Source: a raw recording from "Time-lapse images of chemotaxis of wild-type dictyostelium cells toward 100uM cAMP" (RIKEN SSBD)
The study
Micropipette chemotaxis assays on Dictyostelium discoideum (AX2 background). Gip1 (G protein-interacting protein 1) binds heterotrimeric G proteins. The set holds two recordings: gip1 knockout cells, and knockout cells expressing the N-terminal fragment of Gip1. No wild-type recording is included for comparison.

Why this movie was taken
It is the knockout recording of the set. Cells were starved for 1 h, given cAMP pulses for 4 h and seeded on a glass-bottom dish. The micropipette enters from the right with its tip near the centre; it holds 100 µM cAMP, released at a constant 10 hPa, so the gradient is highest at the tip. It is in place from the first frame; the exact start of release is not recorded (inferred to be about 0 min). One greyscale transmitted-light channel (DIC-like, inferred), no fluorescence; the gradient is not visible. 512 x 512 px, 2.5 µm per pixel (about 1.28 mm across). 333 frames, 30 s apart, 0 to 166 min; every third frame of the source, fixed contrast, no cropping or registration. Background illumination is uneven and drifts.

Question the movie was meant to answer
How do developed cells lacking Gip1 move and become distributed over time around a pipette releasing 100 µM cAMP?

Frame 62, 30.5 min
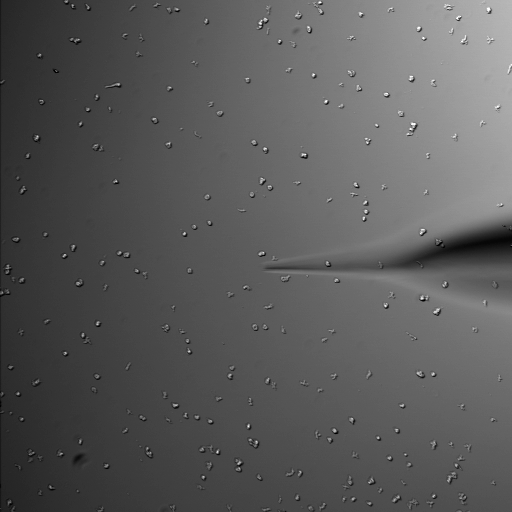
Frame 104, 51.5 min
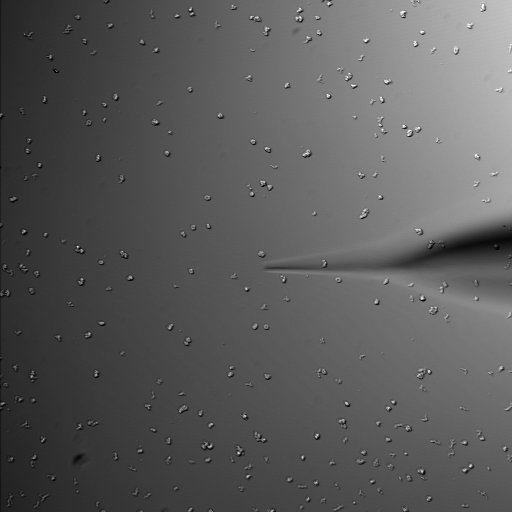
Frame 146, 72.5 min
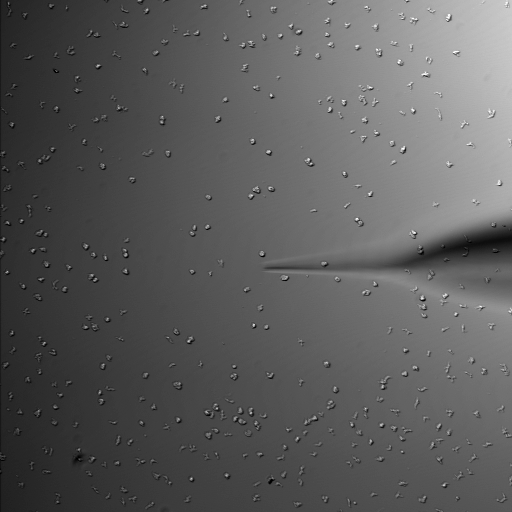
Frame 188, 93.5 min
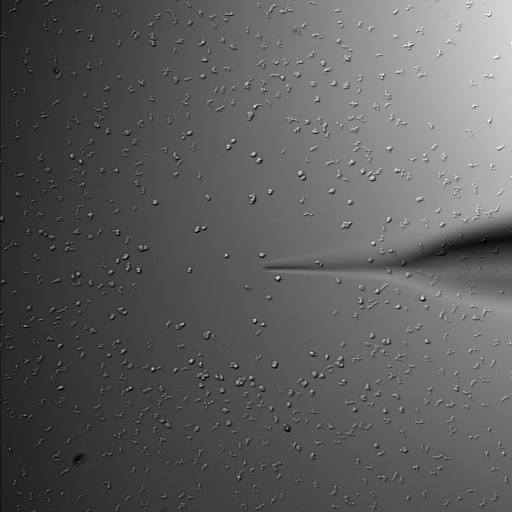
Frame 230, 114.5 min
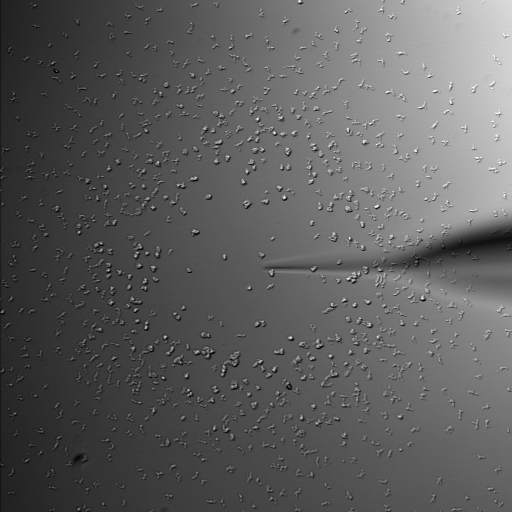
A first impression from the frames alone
Stationary rounded residents resume moving toward the tip in sequence, far ones first. Seen: a compact group about 490 µm from the tip hardly moves until about 50 min, then heads tipward at roughly 3 µm/min. A doublet and a small cluster, each about 280-300 µm away, stay put until about 66-70 min, then gain roughly 95-100 µm at about 1.6-2.4 µm/min. A single cell under the shaft about 150 µm away stays still until about 85-90 min, then creeps in by about 30 µm. These are approximate contact-sheet readings, and identity between panels is assumed. Inference: the inhibited state is reversible and its release spreads inward, opposite to the early rounding. The saturating zone may shrink as cells degrade cAMP or pipette output falls, or nearer cells may adapt more slowly. The notes treat the residents as simply fixed, so this is not explained there.

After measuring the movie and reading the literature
Stalled amoebae restart after an hour, inner ones later
Amoebae lacking Gip1 that sat almost still around a cAMP pipette for about an hour began crawling toward it, mostly at about 55-85 minutes; in this movie those nearer the pipette tended to start later, but the ordering is loose, partly reflects their slower speed, and repeats only in part in a second movie.

Developed Dictyostelium lacking Gip1 were placed around a pipette releasing 100 µM cAMP. The first reader saw compact cells near the shaft stay put and then move in, far ones first, and inferred a reversible block released from outside inward.

What speaks against that comes first. Averaged over all cells, inward speed reaches half its rise at 66-76 min everywhere from 175 to 700 µm, with no significant slope. A clump at 207 µm began creeping at 44.5 min, before the far group. A strict resident sample showed no correlation (n=17, p=0.38).

The restart itself is real. In 30 s tracks the far group (498 µm) starts at 57.5 min, the doublet (280 µm) at 61.5, the cluster (292 µm) at 77.5, and the shaft cell creeps from about 150 to 124-131 µm after about 85 min. On all sides 44 of 76 tracked residents resumed; onset falls with radius (rho=-0.36, p=0.015), outside the -0.24 to 0.24 given by a simulation where all switch together and inner cells are merely slower, but -0.26 after allowing for track end. In a censored test of near-stationary residents, 42 of 52 beyond 400 µm gained 10 µm (median 54.5 min), 15 of 20 at 250-400 µm (72.5 min), 3 of 11 at 150-250 µm and 1 of 3 inside 150 µm (p<0.001). Slower cells cross any fixed distance later, so this mixes late start with slow start. Radius plainly sets the speed reached, from 1.3 to 7.4 µm/min.

The second movie, knockout cells carrying the Gip1 N-terminal fragment, repeats the restart (43 of 76). Its population delay is clearer (slope -6.2 min/100 µm), but its censored resident test is significant in only 3 of 6 settings, and a brightness step falls near its onset. With no wild type, Gip1 dependence cannot be judged.

Cause is untested. Falling perceived cAMP and a common clock, such as maturation or recovery from seeding, are about equally likely (40% each). A memory in residents is hinted at, but in this movie it vanishes among small objects.

The record is silent and the movie's own paper was not found. PMC6219514 reports the near-tip defect by distance, not time; PMC7066204 simulates saturated cells that wait and then migrate. What remains new is the timing in gip1-null cells. Decisive tests: wild-type and rescued cells, a tracer, phosphodiesterase inhibition, and a fresh pipette at 65 min.

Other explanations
1. Common clock: recovery from seeding or maturation at about 65-70 min, distance setting only speed. FOR: flat gip1KO half-rise; similar time in both movies; incoming cells share it. AGAINST: S4 population slope; resident rho outside the common-clock simulation in both movies, though partial rho (-0.26) is near its edge. About 40%, equal to the favoured cause.
2. Slow adaptation or memory in residents. FOR: at 275-375 µm, 75-110 min, residents 1.6 (n=17) vs newcomers 4.0 µm/min (n=81) in gip1KO, p=0.006; 1.2 (n=16) vs 4.3 (n=65) in S4, p=0.0002. AGAINST: small objects only, gip1KO 3.3 (n=7) vs 4.1 (n=61), p=0.46; S4 keeps it (n=11 vs 51, p=0.003); only 2 of 6 small-object or 175-275/375-475 style comparisons per movie reach significance at best; long tracks favour slow cells. About 10%.
3. Unrecorded pipette or gradient change. FOR: release start unrecorded, tracer not shown. AGAINST: similar time in two recordings, no visible event in gip1KO. About 10%.
4. Contact from incoming cells: 4 of the 6 fitted named objects had the nearest centroid more than 45 µm away at onset or shortly around it; the 207 µm clump stayed at 26-32 µm. Diffusible relay not excluded.
5. Threshold reading, tracking and censoring: exaggerate the neat sequence; cannot produce the restart.

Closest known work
PMC6219514 (opened, passages): nearest experiment. Same: gip1-null cells, 100 µM pipette, near-tip defect. Different: binned by distance without time; restart of stationary cells not reported in the passages read.
PMC7066204 (opened, passages): nearest mechanism. Same: saturated cells wait, degrade attractant, then migrate. Different: simulated bridge with initially uniform attractant, no continuously fed pipette, no Gip1.
PMC8369479 (opened, passages): review; gip1-null cells lose chemotaxis especially at high cAMP; no time course seen.
PMC4992739 (opened, passages): model of single cells degrading a saturating ligand; no restart by distance seen.
PMC8362602 (opened, passages): C2GAP1 membrane targeting and a higher cAMP range; no timed recovery seen.
What is left as new: the timing of the restart in gip1-null cells, about one hour, and a loose dependence on distance.

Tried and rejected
Early outward rounding as a population signal: eccentricity falls 0.63 to 0.58 in gip1KO within about 10 min and 0.59-0.60 to 0.58 in S4, so not established. Sector fits too noisy to rank sides. Strict resident hinge sample in gip1KO too small and non-significant. Drift, repeated frames and brightness steps rejected for this movie; S4 has a brightness step at about 64-65 min, close to its onset, so S4 detection there could be affected. Shaft registration unusable; cells beside the shaft were left out of population fits, but not out of resident fits. Projection and excerpting: single-plane images with every third frame (30 s) cannot create minutes-scale stop-and-go; averaging across arriving newcomers could flatten or shift the population half-rise, so residents were tested separately. First-passage test added after first hand-in.

